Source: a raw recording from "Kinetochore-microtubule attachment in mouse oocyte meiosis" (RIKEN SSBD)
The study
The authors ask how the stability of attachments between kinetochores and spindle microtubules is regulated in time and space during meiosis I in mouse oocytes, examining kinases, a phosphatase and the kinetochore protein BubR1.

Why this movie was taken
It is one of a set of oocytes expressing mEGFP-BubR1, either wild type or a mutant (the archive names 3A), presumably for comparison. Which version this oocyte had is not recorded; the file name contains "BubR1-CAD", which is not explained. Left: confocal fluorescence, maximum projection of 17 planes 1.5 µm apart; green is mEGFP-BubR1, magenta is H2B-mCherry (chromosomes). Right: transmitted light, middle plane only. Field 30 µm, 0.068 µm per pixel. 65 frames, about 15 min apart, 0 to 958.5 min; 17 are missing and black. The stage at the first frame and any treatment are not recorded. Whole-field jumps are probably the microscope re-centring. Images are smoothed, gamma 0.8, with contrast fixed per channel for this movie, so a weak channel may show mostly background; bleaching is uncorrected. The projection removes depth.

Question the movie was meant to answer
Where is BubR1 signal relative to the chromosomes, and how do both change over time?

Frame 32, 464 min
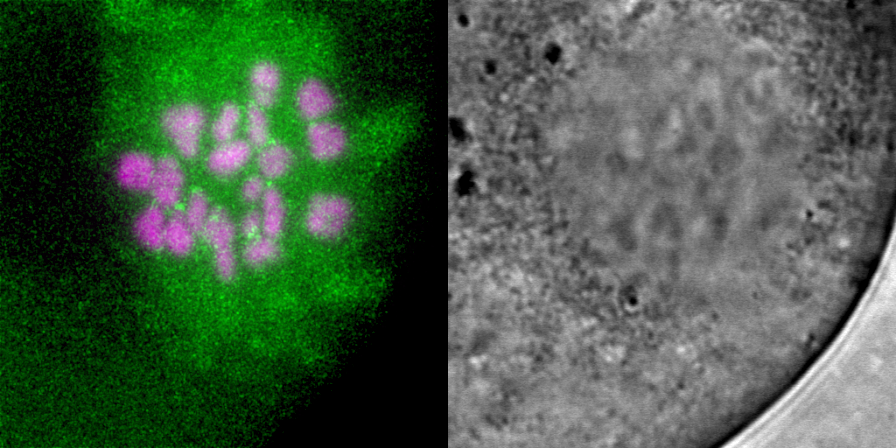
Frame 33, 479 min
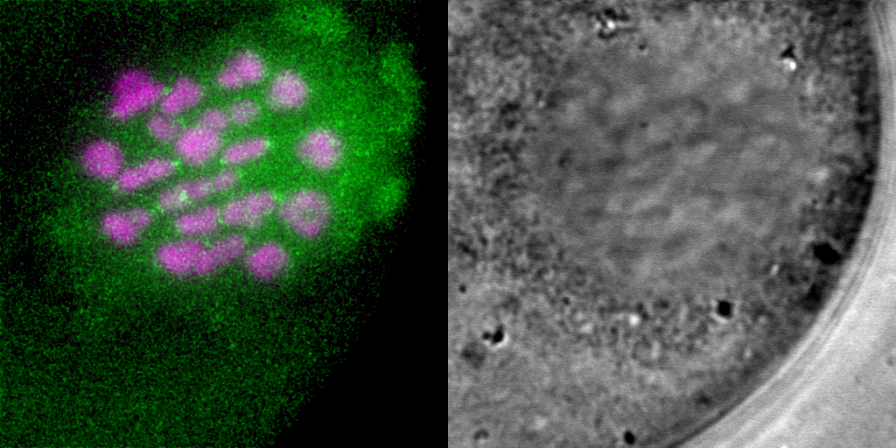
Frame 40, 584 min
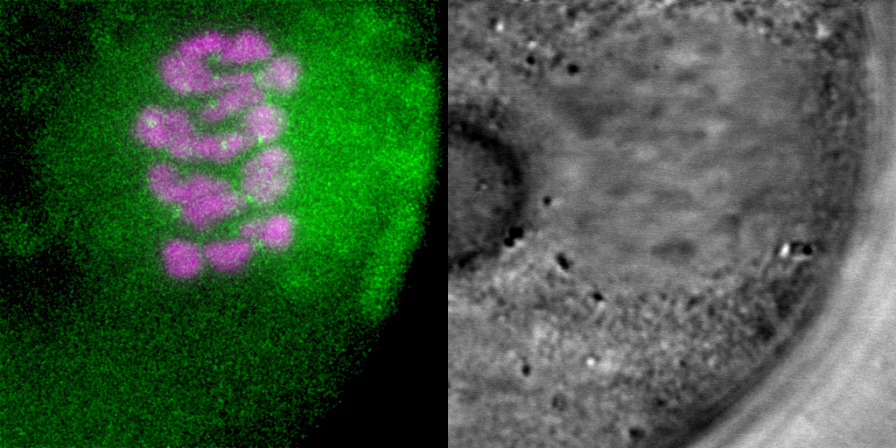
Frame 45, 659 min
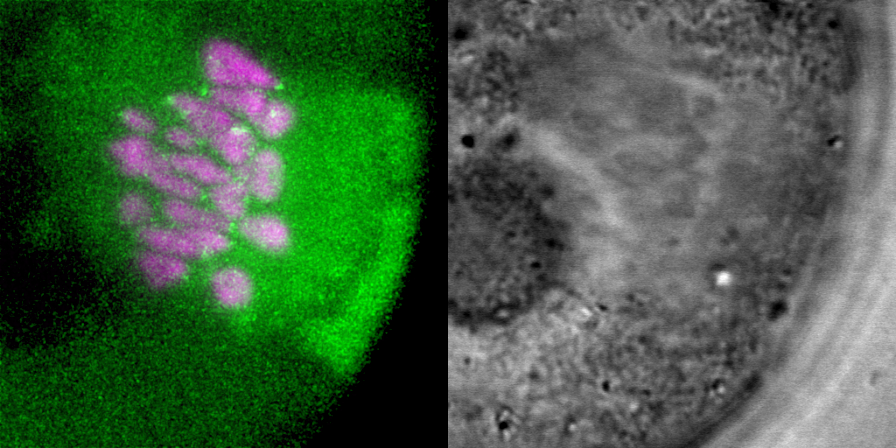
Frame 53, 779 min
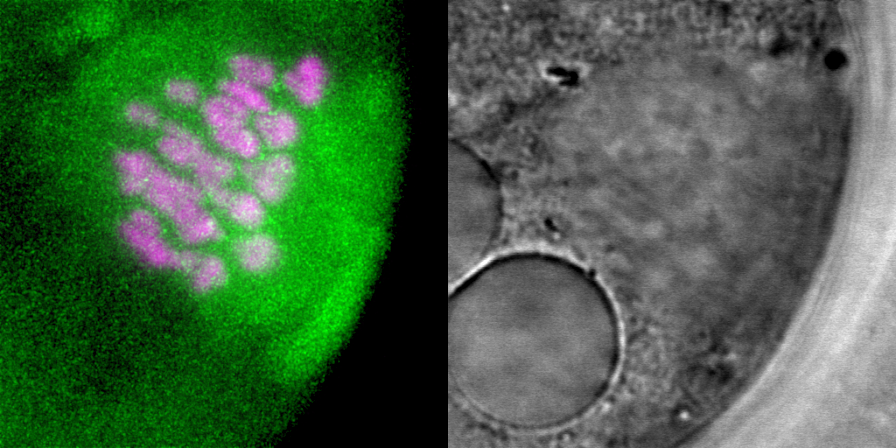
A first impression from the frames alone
Kinetochore BubR1 falls while diffuse BubR1 rises, yet the oocyte does not enter anaphase. Seen: more than 20 foci stand out in the plate, few at most later times and hardly any at 929-958 min, while diffuse mEGFP-BubR1 around the chromosomes brightens under fixed contrast. Inference: falling foci with a growing diffuse pool is hard to explain by bleaching alone, because exchange should refill kinetochores. It hints that binding to kinetochores weakens, as when attachments mature. The hold in meiosis I would then need another explanation: a few signalling kinetochores, excess soluble BubR1 restraining APC/C-Cdc20, or failure downstream of the checkpoint. Known: kinetochore BubR1 falls as the checkpoint is satisfied, and soluble checkpoint complexes inhibit APC/C.

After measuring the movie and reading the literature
Checkpoint protein leaves chromosomes, but this egg stalls
In one mouse egg of four filmed, spots of a checkpoint protein on the chromosomes fade, as they also do in the three eggs that divided, yet this egg had not divided its chromosomes when filming ended and kept a few bright spots; why it stalled was not tested.

BubR1 sits on kinetochores while attachments are immature and leaves as they settle (established knowledge). The first reader saw BubR1 spots fade in one mouse oocyte, the glow rise, and no anaphase.

What could not be tested comes first: no single planes, attachment marker, checkpoint or APC/C readout, bleaching correction or genotype. Causes below are inference.

The fall is there. Contrast of the twenty brightest foci drops from 99 (frames 5-13) to 74 (23-31), 49 (39-43) and 44 (60-65), against chromosome-free peaks of about 24-40. It begins near 165 min, earlier than reported, and is incomplete: about four foci per frame exceed 50 at the end, where none are expected, with the brightest at 84-97. Meanwhile the glow rises from 58 to 136.

A maximum projection hides foci when background grows. To frame 43 that is not enough: at equal glow (72), frame 26 gives 97 and frame 42 gives 47, and matched groups give 77 and 49. After about frame 48 it could be: a harsh projection model reduces pasted early foci to 45-53, close to the 44-48 measured. The late disappearance is therefore not established as further unloading.

The oocyte has not divided by 958 min: summed H2B never halves and chromosomes stay in one group. At frame 32 the spindle abruptly turns and rounds up, unexplained; a swap of oocyte is unlikely but not excluded.

The fall itself is ordinary: it occurs in 4 of 4 oocytes. The three siblings then divide, by roughly 375-435 min; in other3 separating sets are in view with foci at null level. Foci return after the division, under a brighter glow in other3 and other4, and fade again. The simultaneous glow rise is not general: during the meiosis I fall it is flat in the siblings, so it is better read as accumulating expression than as protein released from kinetochores.

Only the stall is unusual, in 1 of 4. Residual signalling kinetochores could hold it, since one bivalent can delay anaphase in half-volume oocytes. But other2 had as many foci, and other4 more, in frames before they divided. Excess soluble BubR1 is possible, as overexpressed Bub3 blocks this transition, though 3 of 3 tagged siblings divided. Damage or downstream failure is equally open; MAD1 loss with meiosis I arrest is already published under proTAME, the nearest case opened.

The source paper could not be opened; its abstract covers BubR1 phosphorylation and PP2A-B56, not this loss or stall. A new case of a known kind, modest interest.

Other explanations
1. Failure downstream of the checkpoint, or damage/phototoxicity (about 35% for the stall). For: abrupt spindle rounding at frame 32, vacuoles from about 569 min; MAD1 can leave while oocytes stay in meiosis I under proTAME. Against: sphere-like vacuoles are also seen in siblings that divided. No APC/C readout.
2. Excess soluble BubR1 restrains APC/C (about 20%). For: Bub3 overexpression blocks this transition. Against: 3 of 3 other tagged oocytes divided; absolute levels cannot be compared because contrast is per movie.
3. BubR1-3A mutant with unstable attachments: not weighable, genotype unrecorded. Against: foci fall and chromosomes stay in one group.
4. Projection masking, tilt, depth or bleaching as the main cause of the fall (about 15%). For: the harsh projection model reproduces frames 48-65; tilt changes at 32-34. Against: frames 26/42, stable H2B, siblings.

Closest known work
Nearest opened: PMC6770151 (passages). Mouse oocytes under proTAME all lose MAD1 from chromosomes and stay in meiosis I. Same: a checkpoint protein leaves, no anaphase. Differs: drug, MAD1. Left as new: only that one undrugged mEGFP-BubR1 oocyte shows a similar picture, with residual foci.
PMC7363986 (passages): Mad2 on kinetochores at 2-4 h, gone by 6 h after GVBD; CDK1-BubR1-PP2A stabilisation. Same: fall in meiosis I. Differs: Mad2.
PMC5347135 (passages): BUBR1 at kinetochores in human oocytes, timing as in mitosis, MPS1-dependent. Differs: human, no stall.
PMC2765619 (passages): Bub3 overexpression blocks meiosis I in mouse oocytes. Differs: Bub3.
PMC2082075 (passages): GFP-Mad2 expression, 51% extrude a polar body. Differs: Mad2.
PMC3220673 (passages): one bivalent delays anaphase in half-volume oocytes. Differs: delay, bisected oocytes.
PMC5665484 (passages): DNA-damage arrest with checkpoint proteins raised at kinetochores. Differs: raised, not lost.
PMC4439927 (BubR1 in mouse oocytes): not openable.

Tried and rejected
First blob count with fixed low thresholds rose late in the movie; it counted noise growing with brightness, and was replaced by local-annulus contrast with a chromosome-free null. The softer count of foci >35 falls less (about 26 to 12-20), partly noise. Hidden anaphase at frames 31-32 rejected: H2B not halved. Masking rejected as the whole cause to frame 43, but not excluded for frames 48-65. The idea that protein lost from kinetochores supplies the diffuse gain is not supported: siblings' foci fall with flat diffuse signal. Late separate-chromosome counts were not attempted because objects overlap. Not run: single-plane measurement, FRAP-type exchange or bleaching correction (no such data).

